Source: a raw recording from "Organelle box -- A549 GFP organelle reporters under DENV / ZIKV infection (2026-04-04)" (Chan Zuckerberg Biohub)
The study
Live A549 human lung adenocarcinoma cells, each well carrying one GFP-tagged organelle marker, were imaged in 3D every 6 h on a spinning-disk confocal, uninfected or infected with Dengue or Zika virus. The collection lets organelle markers and cell appearance be compared across these conditions. For this marker there is one well per condition; fields of one well may overlap and are not independent replicates.

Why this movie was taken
It is one of 9 fields of the Zika-infected PNPLA2 well (A6), not chosen for what it shows. Left: GFP-tagged PNPLA2, a marker for lipid droplets, as a maximum projection that may not span the whole cell depth (gamma 0.7, fixed contrast; the brightest parts can saturate). Right: label-free phase of the same field, one plane, reconstructed from brightfield. No channel reports which cells are infected. Five frames, at 0, 6, 12, 18 and 24 h after the first; filming began a few hours after virus was added (exact delay and dose not given). 0.352 µm per pixel. Cells can move, divide or detach unseen between frames. Bleaching, drift and focus are uncorrected.

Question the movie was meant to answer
Do the PNPLA2 signal and the number, shape or texture of the cells change over 24 h in a Zika-infected well, and does any change differ from the uninfected and Dengue wells?

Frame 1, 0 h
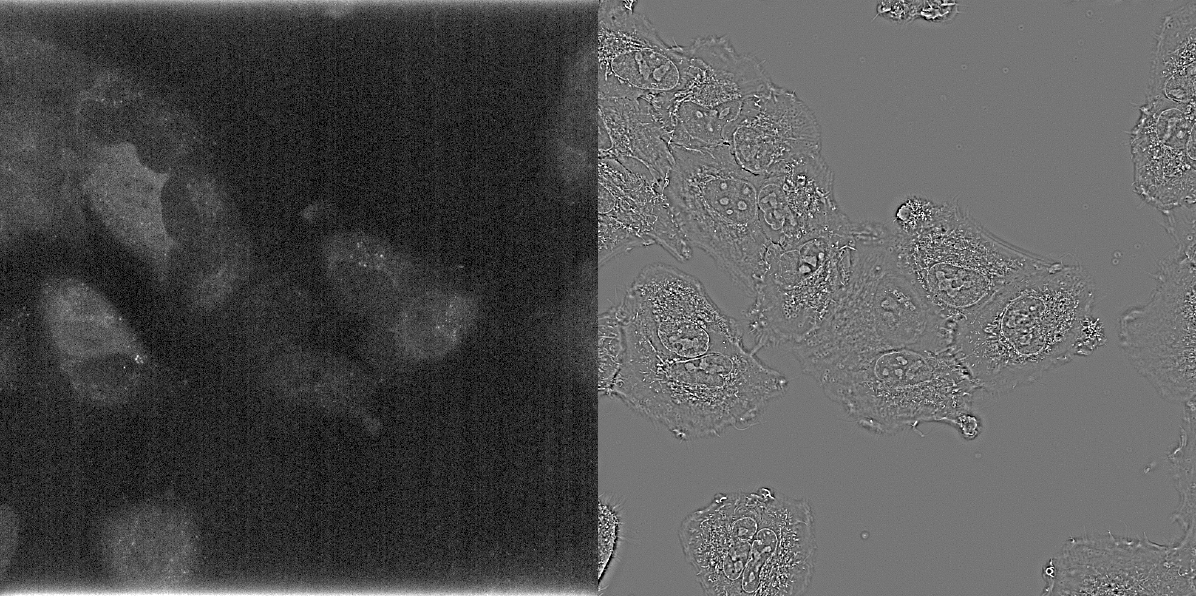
These A549 lung epithelial cells carry GFP-tagged PNPLA2 (ATGL), the lipase that takes the first fatty acid off stored triglyceride. In other cells, PNPLA2 moves between the cytosol or ER and droplet surfaces, where ABHD5 activates it and G0S2 restrains it, so its signal shows where the lipase sits rather than how much fat a cell holds or how fast it is broken down. Zika virus replicates on remodelled ER, the membrane from which droplets bud. Its reported effect on stored fat depends on the cell: it shrinks droplets through lipophagy in hepatoma cells [PMC9667116], but lowers ATGL and lets droplets accumulate in neural cells by 48 h [PMC9992922]. The lipase could therefore relocate or change in amount, in either direction.

A few hours after virus addition, most PNPLA2 is weak and diffuse, with only sparse puncta. These are probably lipase-coated droplets, including a tight cluster at the tip of the brighter cell in the left-hand pair. Levels differ between neighbours: one cell in the upper island is evenly bright up to a sharp border with a dimmer cell, which probably reflects unequal expression or cell thickness. Phase shows mostly flat, spread cells in islands, with clear nuclei, nucleoli and granular cytoplasm. A few small, rough, rounded bodies cling to their margins, perhaps blebs or dying-cell remnants; uninfected cells carry the same bodies at this time, so they are no sign of infection. Widespread cytopathic damage is absent, and nothing here identifies which cells are infected.

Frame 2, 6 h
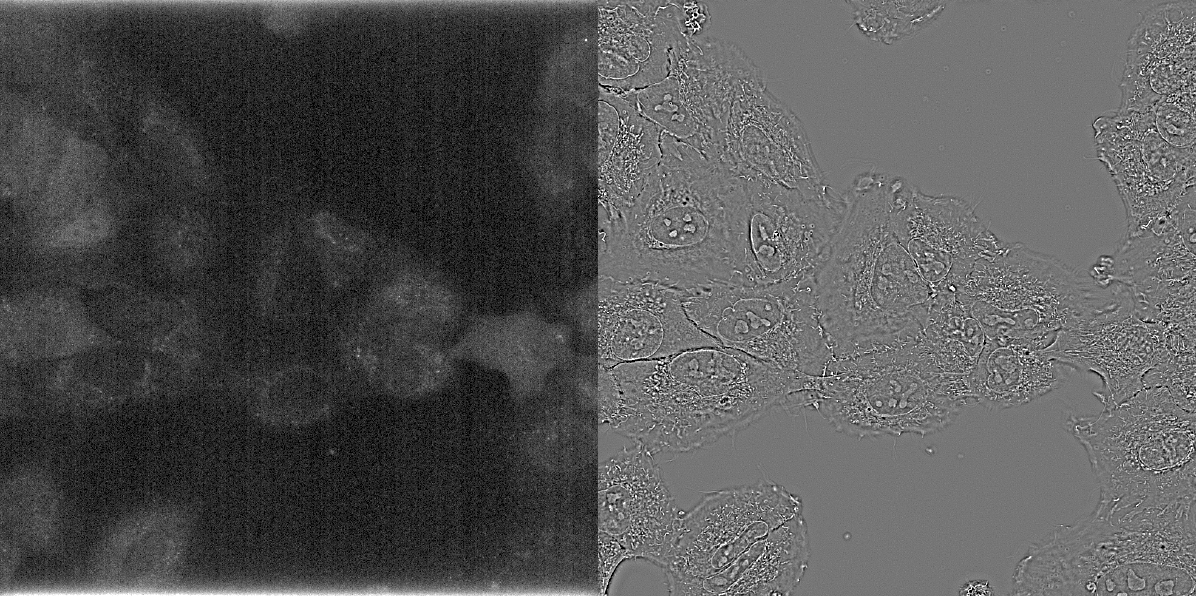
The A549 cells have been crawling and spreading, and their islands are joining up. The central group now meets the cells on its right, bridged by a star-shaped cell evenly filled with PNPLA2, and the left-hand pair has merged into a larger sheet. The central island holds more, smaller cells, from unseen division or arrivals. Such motility and intact, flat cells with clear nucleoli argue against widespread cytopathic damage, though early infection could look identical.

PNPLA2 remains mostly diffuse and excluded from some nuclei, as expected for lipase in cytosol or on ER. Small puncta persist around nuclei in the central cells, so some lipase probably still sits on droplets. The tight cluster in the left-hand pair is no longer evident, and the brightest upper cell, if the same one, is dimmer and softer-edged. Droplet dispersal or consumption could explain the lost cluster, but cell rearrangement, thinning, bleaching or focus could too, so this is not yet a Zika effect.

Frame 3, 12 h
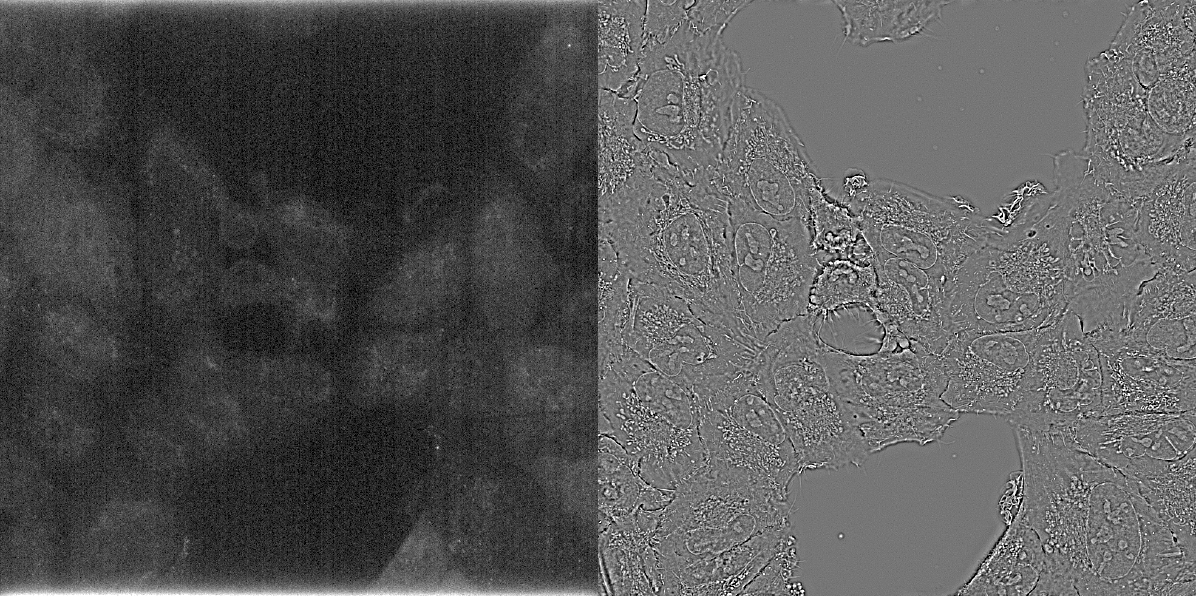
The A549 cells have spread and crowded into an almost continuous sheet, covering about 78% of the field against 49% at the start, closing the space between the left-hand cells and those below and leaving only two large gaps. Most cells remain flat with clear nuclei and nucleoli, so whatever the virus is doing, it has not stopped motility or caused general cytopathic damage. One cell below the upper gap differs: finger-like lines fan out around a granular centre, probably folds in its nuclear envelope.

In the centre, two compact cells with rough, high-contrast borders sit beside a small new hole in the sheet. They may be retracting as they become sick, but daughters respreading after an unseen division would look similar. More rough clumps cling to the free margins, one matching a faint curl of PNPLA2 signal, probably shed or dying-cell membrane; similar clumps line gaps in an uninfected field.

The brightest PNPLA2 areas are dimmer, and the signal is more even across the sheet. Puncta persist in about the same number as at 6 h, spread over more cell area, so their density is roughly 40% below the start. The bright star-shaped cell has left its bridging position, and a bright cell at the lower edge cannot be matched to it. Less droplet-bound lipase per cell is possible, but bleaching, thinner cells or focus could lower the density too, and uninfected fields lose at least as much, so this is not evidence of a Zika effect.

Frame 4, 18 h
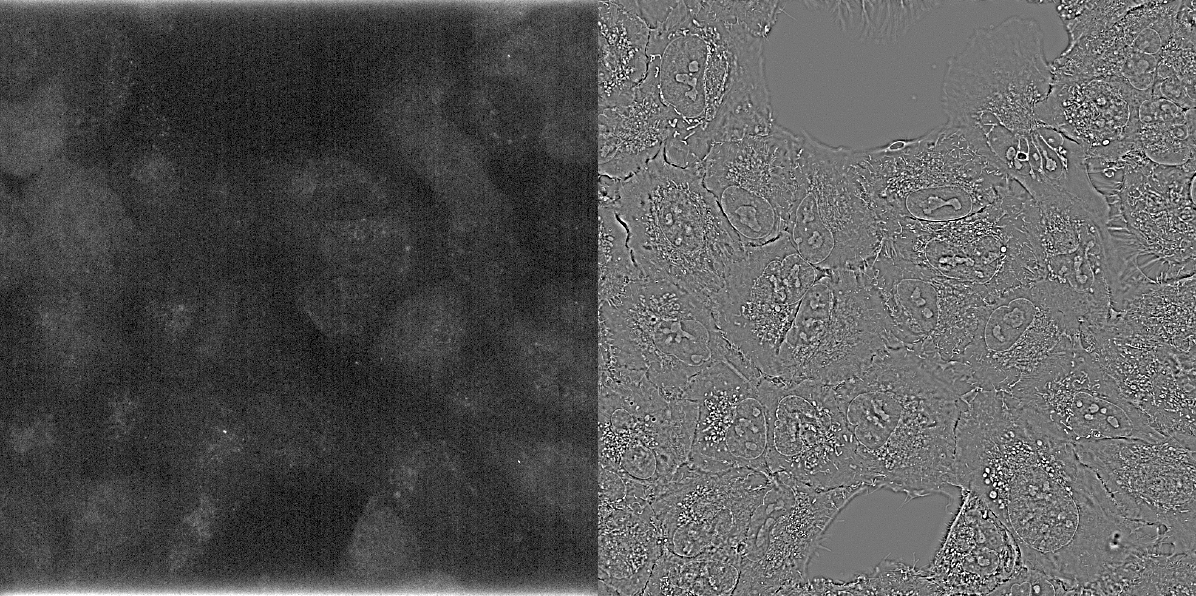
The A549 cells have sealed the small central hole and narrowed both large gaps, and one pushes a broad, thin lamella into the upper gap. The two rough, compact cells are gone from beside the hole, and nearby two flat cells share a straight border. That fits daughters respreading after an unseen division better than spreading death, though the originals could have detached and been replaced. Most rough clumps have also left the margins.

Nuclei in two cells below the upper gap are now misshapen. In the cell extending the lamella, the nucleus is thrown into bright folds that converge on a compact granular patch, with rounded nucleoli lying between them. In the cell just below, the nucleus curves around a round granular patch. In A549 cells, Zika gathers ER and replication vesicles into a one-sided cluster beside the nucleus, asymmetric in about 80% of infected cells by 24 h [PMC13288479], so such a cluster could be pressing on these nuclei. Lobed nuclei also occur in uninfected cells here, so shape alone does not mark infection.

Several other cells pack coarser, rounder granules around their nuclei. Faint PNPLA2 puncta lie over some granule-rich areas, in central cells and beside the lower gap, so some granules are probably lipase-coated droplets; others may be endosomes or lysosomes. Puncta per cell area are unchanged from 12 h. Viral remodelling of lipid or membrane traffic could coarsen the cytoplasm, but so could crowding, ageing medium or a different focal plane. PNPLA2 otherwise remains dim and diffuse.

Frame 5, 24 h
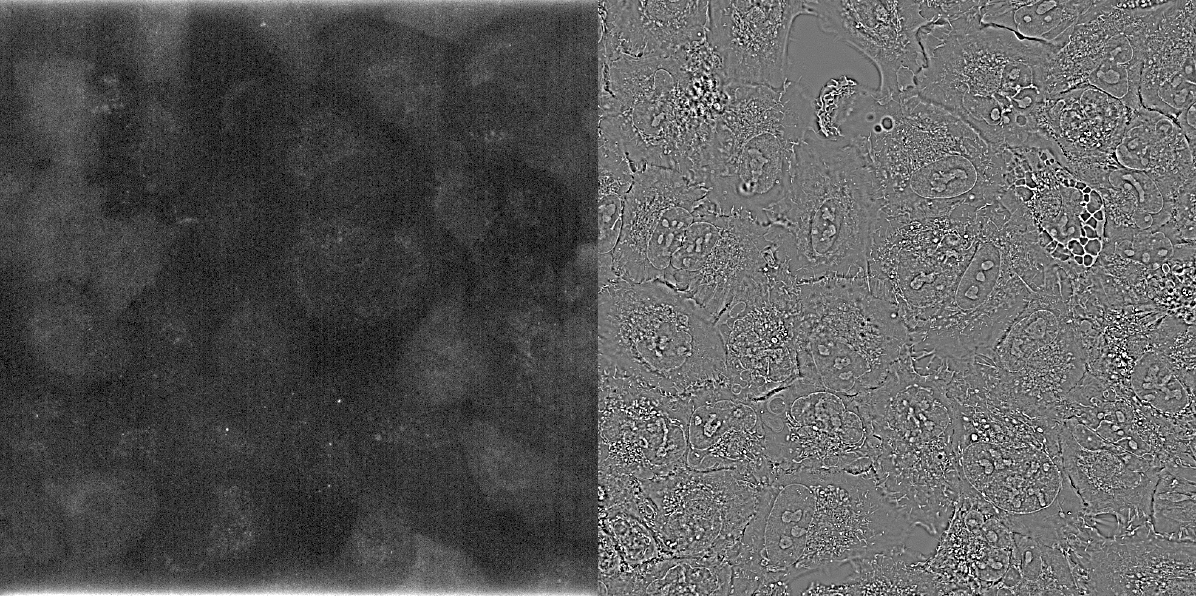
The A549 sheet is nearly closed, at about 97% cover: cells have almost covered the lower gap and shrunk the upper one, so most can still spread. A few now look sick. In one upper-right cell, tightly packed vacuoles, the largest about 7 µm across, crowd around the nucleus, and a similar foamy patch lies at the right margin. Its curved nucleus beside a round granular patch matches the cell with the curved nucleus at 18 h, which had no such vacuoles, so they probably arose within 6 h. The neighbour with the folded nucleus is a separate cell, still folded and not vacuolated. Several other nuclei are also indented beside compact granular patches.

PNPLA2 does not outline the vacuoles; where they are largest its signal is no higher than in the cell-free gap, while the nuclear region and granular patch keep theirs. That argues against giant lipase-coated droplets and leaves swollen ER or endosomes as likelier. Zika drives ER vacuolation and paraptosis-like death in other human cells [PMC9555206], so this is the best candidate yet for a viral effect, though stress can also vacuolate cells. A rough crescent in the upper gap, matched by a faint PNPLA2 arc, is probably shed membrane or a dying cell, and says little about the virus because uninfected cells leave similar crescents.

By contrast, PNPLA2 puncta overlie a coarse granule cluster at upper left, probably droplets, though debris from a dead cell could look similar. Elsewhere PNPLA2 stays dim and diffuse, with no change in puncta per cell area.

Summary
PNPLA2 (ATGL) begins triglyceride breakdown at lipid-droplet surfaces, so its puncta show probable lipase-coated droplets and its diffuse signal the cytosolic or ER pool; neither measures lipolysis. At 0 h, the A549 cells form flat islands with mostly diffuse PNPLA2, a few puncta and unequal levels between neighbours. By 6 h, the cells spread and join islands, and by 12 h form a sheet with two large gaps while the brightest PNPLA2 areas dim and puncta thin out per cell area. Two rough, compact cells beside a small hole at 12 h are gone by 18 h, when the hole is closed, so no local lesion spreads. At 18 h, several cells have coarser perinuclear granules, and two nuclei fold or curve around a compact granular patch. At 24 h, the sheet is nearly closed; the cell with the curved nucleus has probably become the heavily vacuolated one, several other nuclei are indented, and another patch is foamy. Most cells still spread and keep clear nuclear outlines and nucleoli, whatever their infection status.

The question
Partly. Cell cover rises from about 49% to 97% through spreading, with unseen division or migration probably adding cells. Two uninfected fields (about 55–58% to 89–97%) and one Dengue field (69% to 95%) also fill in, so filling is not specific to Zika. Puncta fall from about 6.7 to 4.0 per 1000 µm² of cell by 12 h, then stay level; the uninfected and Dengue fields also fall by 12 h without a later sustained decline, so this gives no evidence of a Zika effect on PNPLA2. Texture is where they part. Phase texture strengthens by 24 h in this and two other Zika fields and in the Dengue field, but not in the two uninfected ones. Cells ringed by vacuoles appear at 24 h in all three Zika fields and neither uninfected field; one Dengue cell is edged by a few clear spaces. This fits a flavivirus effect, but with one well per condition, unmarked infection and uncorrected focus it remains suggestive.

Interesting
1. One cell is packed with vacuoles at 24 h while most neighbours are not, and it probably had none at 18 h. Two other Zika fields each hold a vacuole-ringed cell too. Uneven infection, or stress in a few cells, could cause this. The vacuolation is clear; its cause is uncertain. Staining for Zika envelope or double-stranded RNA, with ER and endosome markers, in infected and uninfected wells would test it.

2. Several nuclei bend or fold around a compact granular patch at 18–24 h, including the one in the vacuolated cell. The patch may be the one-sided cluster of ER and replication vesicles that Zika builds in A549 cells [PMC13288479]. Many nuclei in a Dengue field at 18 h look alike, but some uninfected nuclei are also lobed and none were counted, so confidence is low to moderate. Staining for double-stranded RNA, calnexin and vimentin, with blind scoring of nuclear shape, would test it.

3. The brightest cells, at 0 and 6 h, are filled almost evenly, apparently including the nuclear region, and uninfected wells hold such cells too. They may express more lipase than droplets can bind, or carry cleaved GFP. My confidence is low, since a projection overlays cytoplasm on the nucleus. Optical sections, oleate loading and a GFP immunoblot would test this.

